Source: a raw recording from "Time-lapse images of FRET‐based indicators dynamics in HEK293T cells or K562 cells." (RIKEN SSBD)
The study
Clustered protocadherins are cell-surface adhesion proteins involved in neuronal self-recognition. FRET-based indicators of their binding between cells are tested in live HEK293T cells. Two separately transfected populations were co-cultured and imaged 24 h later: one expresses mouse protocadherin γB2 with the donor mTurquoise2 in extracellular domain EC1, the other γB2 with the acceptor Venus in EC5. Both lack the intracellular domain.

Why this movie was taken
It is one of several one-minute recordings comparing original with optimized linkers, and matched with mismatched protocadherin pairs. This one is the matched γB2 pair with original (pre-optimization) linkers. Confocal, 60x, one plane, one donor-acceptor cell contact. Both panels show the same 27.6 x 7.2 µm field: top, cyan, donor (405 nm excitation); bottom, yellow, acceptor excited directly at 515 nm, not a FRET channel. 60 frames, about 1.03 s apart, 0 to 61.0 s. Between frames 10 (9.3 s) and 11 (10.4 s) a brief 515 nm pulse was aimed at a 2.8 µm circle, not drawn, centred about 56% from the left and 38% from the top of each panel, to bleach Venus. Donor brightening there would indicate FRET. Lightly smoothed, enlarged 3x, fixed contrast per channel, no drift or fading correction.

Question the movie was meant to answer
Does donor or acceptor signal along the contact change after the pulse, where, and how does it behave afterwards?

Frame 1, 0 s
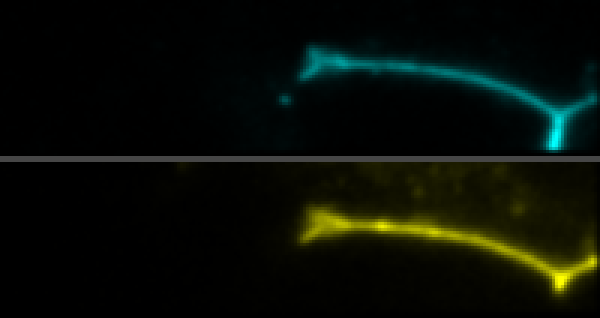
Two HEK293T cells are holding onto each other through protocadherin γB2, which has collected where their membranes meet. From other work, clustered protocadherins bind in trans as antiparallel dimers through EC1 to EC4, so EC1 of one molecule lies near EC4 and EC5 of its partner. That should bring mTurquoise2 on one cell close to Venus on the other, and cis interactions can link such dimers into lattices.

Here both proteins follow the same arc, roughly 11-12 µm long, while little signal marks free membrane, as expected if binding traps γB2 at the contact. Venus-positive puncta above the arc suggest that the acceptor cell lies on that side, with some protein in secretory or endocytic compartments. At the three-way junction, one branch is rich in donor but carries Venus only in a short stub, so it is probably a contact between donor cells. The wedge at the other end may be folded or obliquely cut membrane.

The contact is still unbleached, with Venus slightly uneven along it. Co-localization shows shared location, not FRET. The pulse will hit the wedge and adjoining arc: a local donor rise as Venus falls would indicate energy transfer, and any Venus recovery would report how freely γB2 exchanges.

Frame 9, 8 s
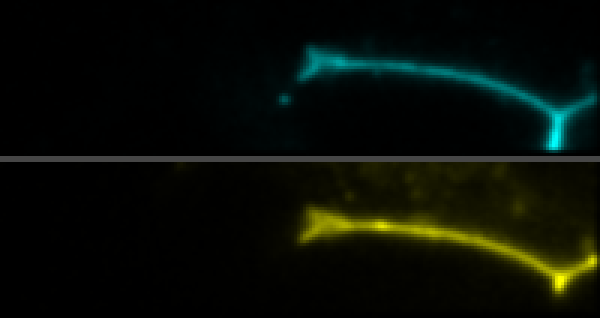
Protocadherin γB2 is holding a steady adhesion, so these seconds serve as the pre-bleach baseline. Venus and mTurquoise2 keep the same distribution along the arc, wedge and junction branches, and donor brightness shows no clear trend. The wedge may lose a little Venus signal, which repeated imaging could explain, so small later declines need comparison with the rest of the contact.

The Venus-rich spot on the arc, just beyond the planned target, stays in place. Its γB2 is therefore not visibly dispersing or drifting over 8 s, as expected for a trans-bound cluster or stable membrane fold, although molecules could still exchange within it unseen.

The acceptor cell's interior is livelier: a faint Venus punctum becomes visible beside the wedge at about 3 to 4 s and lies farther into the cell by 8 s, roughly half a micrometre away. It is probably a trafficking vesicle. One optical plane cannot show whether it budded from the contact or merely passed into focus.

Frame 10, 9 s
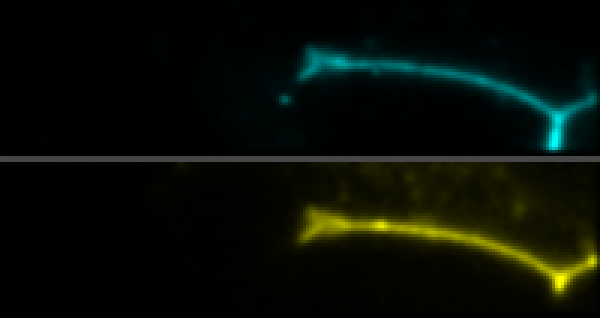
The γB2 adhesion is unchanged in this last view before the pulse. mTurquoise2 and Venus keep the same distribution along the arc, wedge and junction branches, and neither shows a change beyond frame-to-frame flicker. The trans-bound population therefore looks stable on the one-second scale, though steady brightness would also fit molecules exchanging in balance. Only bleaching can separate those possibilities.

The Venus-rich spot just outside the target is still in place, so it can serve as a nearby unbleached landmark. In the acceptor cell, the small punctum beside the wedge has become fainter and less distinct, while the larger one nearer the junction stays put. The small one has probably moved partly out of the focal plane, as a mobile vesicle would, but at this signal level noise could explain it. Its fading does not show delivery of γB2 to the contact.

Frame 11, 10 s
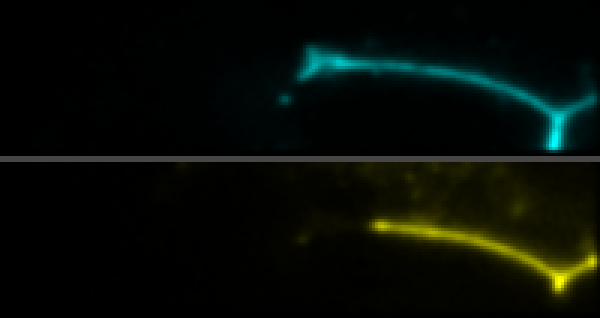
The pulse has destroyed Venus fluorescence without removing the adhesion. About 93% of the acceptor signal is gone from the wedge and its narrow end, while mTurquoise2 still marks γB2 there. Across the bleached stretch the donor has brightened by about 20% in one frame, roughly twenty times its flicker before the pulse, while the unbleached arc stays within about 1%. This is what dequenching predicts: mTurquoise2 on EC1 was probably passing energy to Venus on the partner's EC5, and now emits that energy itself. Some cyan fluorescent proteins brighten by 10-15% under yellow-excitation light alone (PMC3072413), so part of the gain could be photoactivation of the donor.

The Venus-rich spot now caps the unbleached arc. It has lost about a quarter of its Venus, probably at the circle's blurred edge, and its donor gains only about 4%, so the rise follows the loss of acceptor. The sharp boundary shows no visible γB2-Venus invasion within about a second. A faint trace remains through the wedge, and a brighter remnant at its tip likely lay outside the circle. The small punctum beside the wedge is also gone, probably bleached, since it lay inside the target, though it was already fading.

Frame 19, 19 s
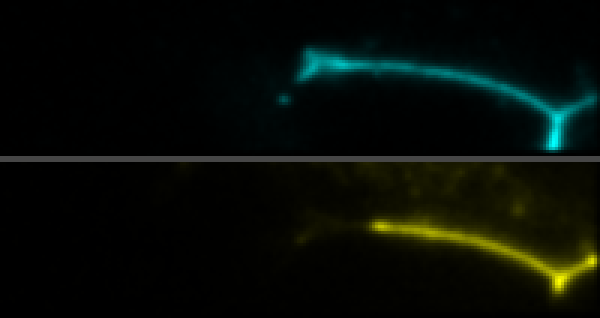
The γB2 adhesion is holding its bound molecules almost in place: nine seconds after the pulse, Venus still stops sharply at the spot capping the unbleached arc, with no visible advance into the bleached stretch. Free membrane proteins would usually blur such an edge within seconds, so most γB2-Venus here is probably held by trans binding, perhaps reinforced by cis lattice contacts. The missing intracellular domain makes direct cytoskeletal anchoring through that domain an unlikely cause. In HEK293 contacts, the related γB4 without this domain does assemble into ordered arrays (PMC11830823).

The very faint Venus trace through the wedge was already present just after the pulse. It has grown only from about 7% to 11% of its starting level, much of that in the first second. A small mobile pool may be entering from unbound acceptor-cell membrane, but reversible Venus photoswitching could look the same.

The mTurquoise2 gain persists: the bleached stretch stays about 18% above its level before the pulse, including at the wedge's narrow end, while the unbleached arc is unchanged. A step that lasts while Venus stays absent strengthens the FRET reading and shows no sign yet of restored quenching or donor bleaching.

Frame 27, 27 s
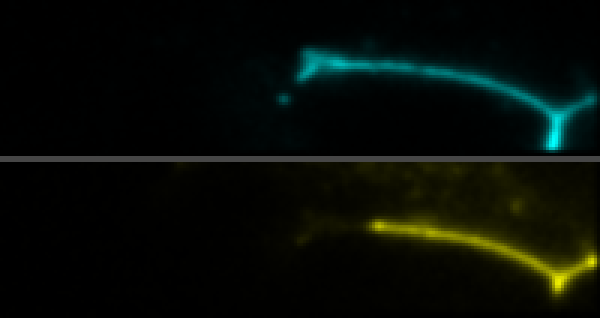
The γB2 adhesion remains nearly locked in place 17 s after the pulse. The Venus edge still sits at the rich spot and is no broader than it was just after bleaching, about 0.4 µm; the edge and spot have shifted together by less than 0.1 µm as the contact drifts. As a rough estimate, that puts diffusion along the contact below about 0.001 µm²/s, well below typical values for free membrane proteins. Trans binding, probably with cis lattice links, remains the likeliest restraint.

The faint Venus trace through the wedge persists without clearly strengthening. That fits a small pool, mobile or photoswitched, that returned early, rather than steady refilling from the arc. The arc and spot dim slightly, probably from repeated imaging, which would also mask slow recovery.

mTurquoise2 stays strong where the wedge narrows into the arc, still about 20% above its level before the pulse. With most Venus still absent, little quenching should have returned, so this still fits FRET loss.

In the acceptor cell, the larger Venus punctum only jitters in place, showing no delivery to the contact.

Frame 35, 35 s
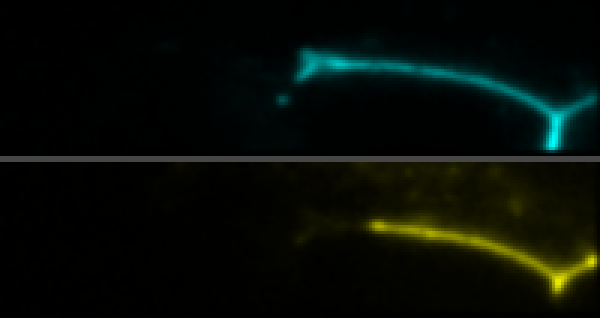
The γB2 contact barely changes over these eight seconds, so its restrained state now extends to about 25 s after the pulse. Venus still ends at the rich spot, and the faint trace through the wedge gets no brighter. The spot and the unbleached arc dim slightly together. If γB2 were leaving the spot for the bleached stretch, the spot should fade faster while its neighbour filled in, so slow photobleaching is the likelier cause.

The lack of refilling shows little lateral exchange, but not that each trans bond is long-lived: a molecule could release its partner and rebind nearby without crossing the edge. It also tests only the acceptor cell's γB2.

mTurquoise2 holds its gain at the wedge's narrow end, about 20% above its level before the pulse, and does not fade along the unbleached arc. Imaging therefore bleaches Venus but hardly touches the donor, and nothing suggests returning FRET. The larger Venus punctum flickers in place, giving no sign of delivery to the contact.

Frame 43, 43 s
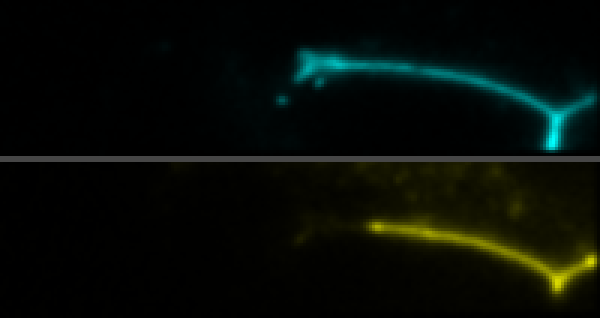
The donor cell shows a new γB2 carrier beside the otherwise static adhesion. An mTurquoise2 punctum absent at 40 s appears by 42 s, just inside the donor cell near the bleached wedge. One second later it lies roughly 0.4-0.5 µm away, shifted mostly parallel to the contact toward the wedge tip and slightly deeper. It is probably a trafficking vesicle; that step would suit motor transport, but one step cannot exclude diffusion. It may have budded from the contact, arrived from the secretory pathway or entered the focal plane. Missing Venus does not show that it carries donor alone, since any partner internalized from the bleached stretch would be dark.

About 33 s after the pulse, Venus still ends at the rich spot and the wedge trace has not strengthened, so lateral exchange remains restricted. mTurquoise2 stays about 20% above its level before the pulse where the wedge narrows, and the unbleached arc keeps its donor brightness, so there is no sign of returning FRET.

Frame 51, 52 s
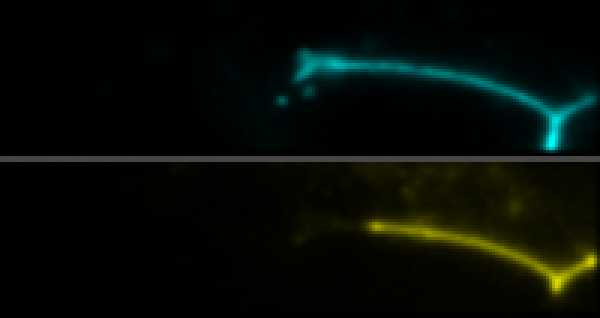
The donor cell's mTurquoise2 carrier makes a back-and-forth excursion beside the bleached wedge instead of leaving in one direction. It drifts toward the wedge tip, jumps about half a micrometre between 47 and 48 s, and is indistinguishable from the tip membrane by 49 s. By 51 s a punctum is separate again, and by 52 s it lies deeper in the cell and dimmer. If this is one vesicle, it probably approached or briefly docked without fully fusing; fusion followed by a new budding event cannot be excluded. The reversal weakens sustained one-way motor transport and favours confined diffusion or bidirectional movement. A neighbouring donor punctum moves far less over these seconds, so the slow drift of the contact does not explain the excursion.

About 42 s after the pulse, Venus still ends at the rich spot, with an edge as sharp as just after bleaching. That lowers the rough diffusion ceiling along the contact to about 0.0005 µm²/s. The wedge trace and tip remnant dim only about as much as the unbleached arc does under imaging. mTurquoise2 remains about 20% above its level before the pulse where the wedge narrows, with no drop that would signal returning FRET.

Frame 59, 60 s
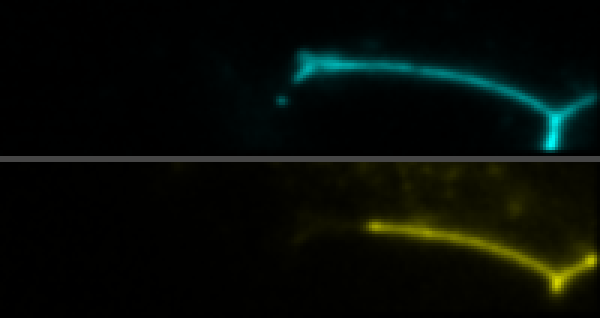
The donor cell sends its γB2 carrier inward, away from the contact. The mTurquoise2 punctum moves about 0.5 µm between 52 and 53 s, then about 2.3 µm by 55 s, close to 1 µm/s. If this is one vesicle, that fast run fits microtubule motor transport better than confined diffusion, with the previous reversal making bidirectional motors plausible. It then slows, dims by 57 s and is gone by 59 s, probably out of focus. The stationary punctum it passed lies in line with the wedge tip, so it may be a membrane-attached spot rather than a vesicle.

The adhesion still resists exchange about 50 s after the pulse: Venus ends at the rich spot, and the wedge trace remains very faint. mTurquoise2 stays roughly 17% above its level before the pulse where the wedge narrows; the contact end has slid about a quarter of a micrometre since the start, which can make a fixed point there look dimmer. The unbleached arc keeps its donor brightness, so the rise still supports FRET that was lost with Venus and has not returned.

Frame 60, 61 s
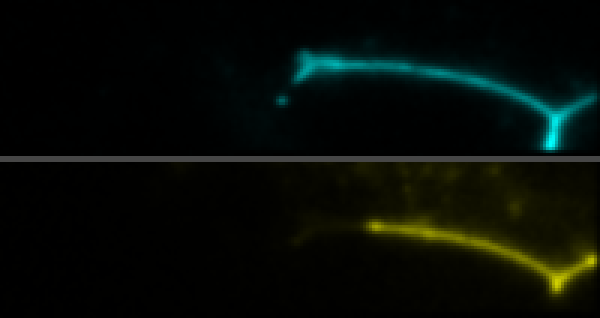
The γB2 adhesion does not visibly change in this last second, so the recording ends with the contact still holding its molecules in place about 51 s after the pulse. Venus stops at the same rich spot, and the trace through the wedge differs only by flicker. The stationary mTurquoise2 punctum and the larger Venus punctum also stay put, and the donor carrier has not returned.

Taken together, the acceptor cell's γB2 barely exchanges along the contact within a minute, most likely because trans bonds, perhaps reinforced by cis links, restrain it. mTurquoise2 rose about 20% where Venus was bleached and kept most of that gain, about 15%, to the end, while the unbleached arc stayed constant. That supports energy transfer between bound partners, with an apparent efficiency near 15-17%. The original linkers probably limit it: recordings of the same pair with optimized linkers show larger rises, about 37% and 48%. The mismatched pair is still needed to show that the transfer depends on matched binding.

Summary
Two HEK293T cells adhere through protocadherin γB2, which gathers where their membranes meet. From other work, EC1 to EC4 of opposing molecules bind antiparallel, which should bring mTurquoise2 on EC1 near Venus on the partner's EC5. From 0 to 9.3 s both proteins share a steady arc and wedge. By 10.4 s the pulse has removed about 93% of Venus from the wedge and its narrow end, while mTurquoise2 remains and brightens by about 20% across the bleached stretch. Through 61 s Venus still ends sharply at a rich spot on the arc, with only a faint trace in the wedge. The edge, the spot and the wedge shift together by about a quarter of a micrometre, so the edge's displacement is drift of the contact, not spread of γB2. Acceptor-cell γB2 therefore exchanges little along the contact, probably because trans binding, perhaps with cis links, restrains it. Between about 42 and 59 s a donor-cell carrier appears, moves beside the wedge, then runs inward and disappears.

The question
Yes, both change. Between 9.3 and 10.4 s Venus nearly vanishes from the wedge and adjoining arc, leaving about 7% in the wedge; this reaches about 11% by 19 s and then stays there once imaging loss is allowed for. The unbleached arc loses about a fifth of its Venus over the minute, from repeated imaging. mTurquoise2 steps up about 20% across the bleached stretch, while the unbleached arc stays within about 1%. Following the moving contact, the gain holds near 18% to about 50 s and is still about 15% at the end. This supports FRET with an apparent efficiency near 15-17%. Two other recordings with original linkers rise by 16% and 19%, and two with optimized linkers by 37% and 48%, so the gain depends on the linkers. Light-induced brightening of cyan proteins, 10-15% in CFP (PMC3072413), could contribute but would not explain that difference easily. Dependence on matched binding still needs the mismatched pair.

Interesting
1. The sharp Venus edge suggests that acceptor-cell γB2 is restrained despite lacking its intracellular domain: the edge does not broaden in 50 s, which puts diffusion below about 0.0005 µm²/s. I am confident that exchange is slow, but less sure why. Single γB2 trans bonds are weak in solution (PMC5106212), while γB4 without its intracellular domain forms ordered arrays at HEK293 contacts (PMC11830823), so a lattice is plausible. FRAP of cis-interaction mutants, mismatched pairs and contact-free membrane would separate lattice, trans binding and slow intrinsic diffusion.

2. The faint Venus trace is present in the wedge at 10.4 s, grows mostly within the first seconds and then stops, rather than spreading from the arc. It could be a small mobile pool supplied from free membrane, or Venus photoswitching back. A similar small step in the first second appears in the four sister recordings I compared, which leans toward photoswitching but does not prove it. Bleaching fixed cells would test photoswitching; bleaching the surrounding free membrane as well would test supply.

3. The donor-cell carrier ran inward at roughly 1 µm/s around 53 to 55 s, which fits microtubule transport. I am moderately confident of that, but not that it budded from the contact or carries partner protein. Faster volumetric imaging with nocodazole would test transport, and a surface label applied beforehand would test endocytosis. An unbleached contact could show whether such carriers contain Venus.

